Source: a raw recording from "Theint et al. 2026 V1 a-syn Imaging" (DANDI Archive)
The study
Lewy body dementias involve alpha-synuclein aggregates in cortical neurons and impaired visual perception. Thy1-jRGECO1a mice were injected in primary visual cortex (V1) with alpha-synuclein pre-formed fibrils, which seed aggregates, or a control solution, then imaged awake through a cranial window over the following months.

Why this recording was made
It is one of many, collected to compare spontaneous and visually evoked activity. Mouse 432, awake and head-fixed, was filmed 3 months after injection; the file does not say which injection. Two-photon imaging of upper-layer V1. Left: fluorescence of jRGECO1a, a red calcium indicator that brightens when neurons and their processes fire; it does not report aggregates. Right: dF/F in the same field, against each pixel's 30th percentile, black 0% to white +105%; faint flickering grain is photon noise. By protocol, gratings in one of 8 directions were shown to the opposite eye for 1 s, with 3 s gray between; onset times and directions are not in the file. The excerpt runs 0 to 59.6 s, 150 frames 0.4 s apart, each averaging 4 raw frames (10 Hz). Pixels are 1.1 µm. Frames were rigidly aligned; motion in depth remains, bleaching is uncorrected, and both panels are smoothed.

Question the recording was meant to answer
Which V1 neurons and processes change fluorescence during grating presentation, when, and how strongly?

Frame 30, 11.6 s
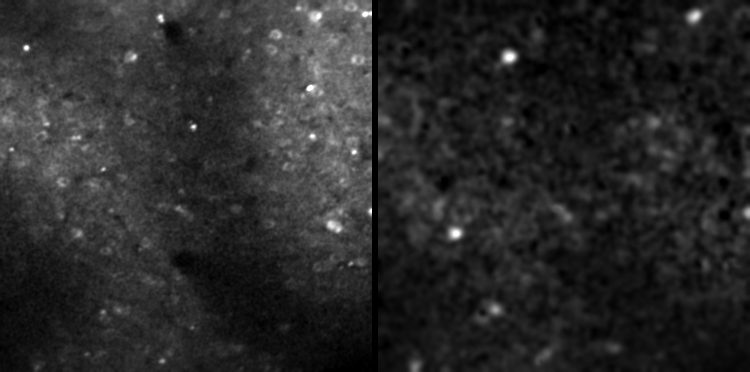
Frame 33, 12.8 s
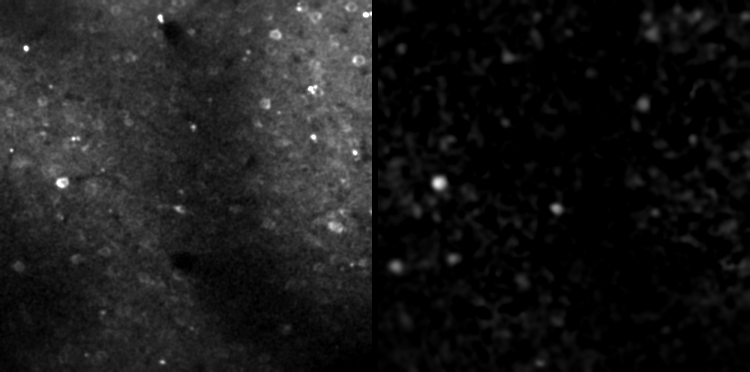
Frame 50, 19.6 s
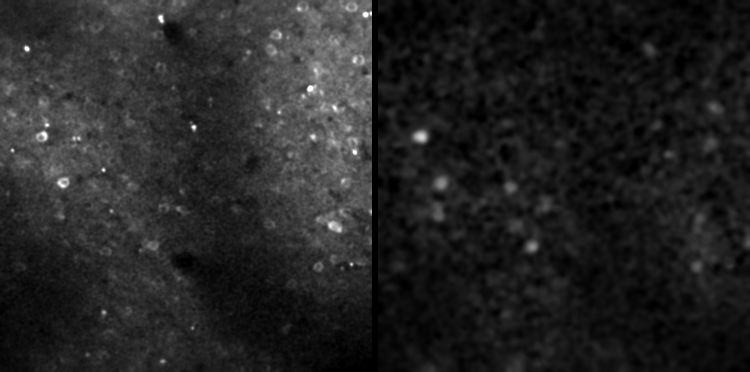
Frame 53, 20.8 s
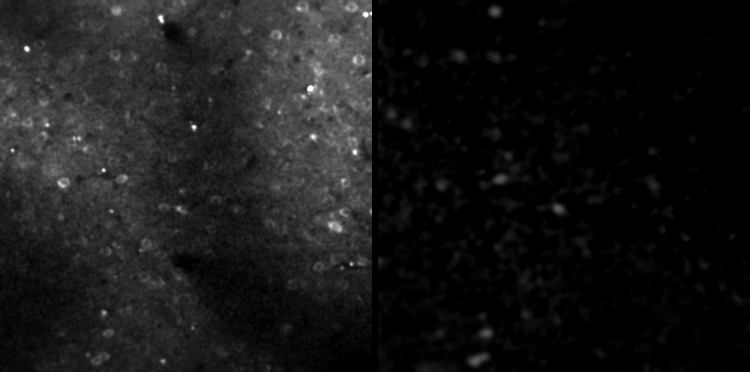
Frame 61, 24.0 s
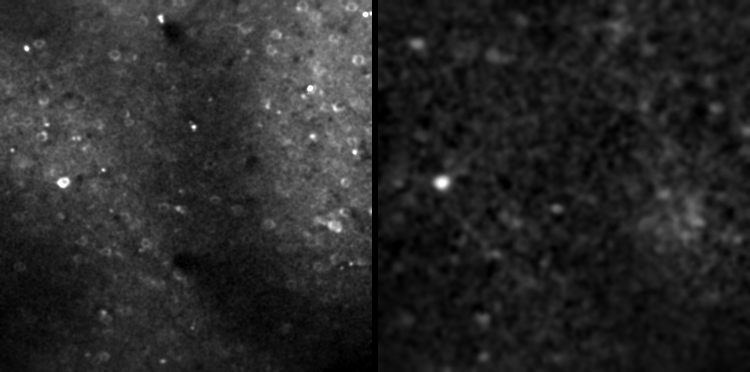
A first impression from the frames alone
Distant neurons co-fire as an off-beat ensemble. Seen: the upper-right soma and one or both lower-left somata are raised together at 6.8, 10.0, 11.6, 34.0, 45.2 and 45.6 s. All of these fall between the 4 s shared peaks or while neuropil is low. At 44.0 s, on the beat, the upper-right soma is weakly raised and the lower-left pair is not evident. At 32.8 and 35.6 s the lower-left cells rise without it, so the coupling is strong but not absolute. The notes describe these cells separately and do not link them. Established: spontaneous cortical activity can recruit distributed ensembles, and arousal or locomotion modulates many V1 cells. Inference: this may be an internally driven or arousal-linked group separate from the grating-driven one. The episodes near 10 and 45 s follow the visible tissue movement at 7.6 to 8.8 s and 42.4 s by a few seconds. No such movement was noted before 6.8 or 34.0 s.

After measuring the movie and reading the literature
Two distant visual neurons often brighten together
In one minute of film, two nerve cells about 0.39 mm apart in a mouse's visual cortex brightened together at all six peaks of one of them, three of which fell while the tissue image was shifting, so shared movement or arousal is a likely but unproven and only partial cause.

Two tests that the interpretation needs could not be run: running and pupil traces and grating onsets are not in the file. The test that could be run, motion regression, came out partly against a pure movement account.

Seen: UR and the left lower cell, LLa, about 390 um apart, brighten together. LLa is raised at 6 of 6 UR peaks and UR at 5 of 6 LLa peaks, against 0.24 expected per peak. Their r is 0.69 after neuropil correction, with 13 of 3794 far pairs higher. Yet the pair was picked by eye and 24% of shuffled sets contain one as strong. The second lower-left cell adds nothing once LLa is regressed out (r -0.04), so the claim covers one pair, not three cells.

Off-beat holds for 4 of 6 UR peaks. Two of 6 (11.6, 43.6 s) sit next to the shared 4 s peak, and at 43.6 s both cells rise, contrary to the reader's exception.

Many events lie in or near two spells of image movement. With active cells masked from the motion measure, UR and LLa are the 3rd and 2nd most raised of 88 cells, and 29 of 88 are raised. This fits published movement modulation of layer 2/3 cells under gratings. But 3 of 6 UR peaks fall outside the masked motion frames, UR-LLa stays at 0.51 with motion regressed out, 0.54 remains within hand-set epochs, and one joint event at 34 s is motion-free. In still frames r is 0.42, or 0.23 without that event. Shared movement or arousal is therefore a likely partial cause, about 50%, inferred from image motion.

In the black-screen movie of the same field r is 0.09; LLa does not follow motion there, and 7 of 88 cells are raised but 12 lowered. This speaks against a stable coupling, and also against motion raising this group in every condition; with only 5 events it is weak evidence.

Late or OFF grating responses remain open: events favour certain cycle phases, but p is about 0.06 on a harmonic chosen afterwards, and neither cell repeats well at the 32 s population period.

Averaging to 0.4 s hides fine order, and the 59.6 s excerpt gives few events; r in thirds is 0.77, 0.34, 0.73. Neither step would create distant co-brightening. Static puncta change by at most 0.17, although one correlates 0.45 with UR.

The source preprint could not be read. The nearest opened work is PMC5030095; PMC11888233 reports shared variability in distant locomotion-tuned pairs. What is left as new is this particular pair. Injection type is unknown, and nothing here bears on alpha-synuclein.

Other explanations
(1) Grating-locked late or OFF responses, perhaps state-gated, about 20%. For: neuropil cycle 4 s; population repeats at 32 s (lag-80 autocorrelation 0.36 against 0.06-0.19 at other lags); events of the four movers favour phases 3-5 and 9. Against: after clustering, n = 12, Rayleigh p about 0.06 on a harmonic picked afterwards; UR and LLa lag-80 only 0.28 and 0.32, though UR lag-90 is 0.46. Needs onset times. (2) Internally driven ensemble independent of movement (the reader's alternative), about 18%. For: partial r 0.51, 3 of 6 UR peaks outside motion, off-beat still-frame r 0.55 with 0.8% of pairs higher. Against: still-frame r 0.23 without 34 s; no coupling with a black screen (few events). If DG coupling held at black-screen amplitudes, simulated r is 0.29-0.70 (5-95%), above the observed 0.09; the simulation resamples DG events and ignores their scarcity there. (3) Chance pair found by eye, about 10%. For: 24% of shuffles. Against: 6 of 6 coincident peaks. (4) Focus or neuropil artefact, about 2%. Against: 5 static puncta change at most 0.17, soma-shaped signal; for: one punctum (26,47) correlates 0.45 with UR.

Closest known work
Nearest: PMC5030095 (passages read): 47% of layer 2/3 excitatory cells are locomotion-responsive during gratings, 28% in darkness. Same: many cells raised with movement under gratings (29 of 88 here), fewer in the dark condition (7 of 88). Differs: running measured; darkness, not black screen; no pair analysis. PMC11888233 (passages read): L2/3 locomotion-tuned pairs over 275 um apart can share response variability, more in M2-negative interpatches. Differs: trial-based, module maps. PMC8376248 (passages read): V1 L2/3 ensembles in spontaneous and evoked activity, some cells locomotion-correlated, some ensembles transient. Differs: 5 min sessions, statistical ensemble detection. Left as new: only this particular pair in this mouse.

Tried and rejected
LLb as a third member. Focus, registration or duplicate-frame artefact (largest residual shift 0.25 px; static puncta). Contamination of the motion index by activity: masked 33% of pixels and repeated; effect weaker but present. Motion as the full explanation: rejected, partial r 0.51. Slow drift: high-pass leaves 0.45-0.54. Coupling carried to black screen: not found, low power. Excerpting and averaging: 4-frame averaging (0.4 s) hides order and finer synchrony, and a 59.6 s excerpt holds only two motion bouts and six UR peaks; neither creates co-brightening 390 um apart, but r over so short a clip is unstable (thirds 0.77, 0.34, 0.73). Single-plane imaging: motion in depth could alter brightness; checked with puncta only. Not run: full 1500-frame recording, running, pupil, onsets.

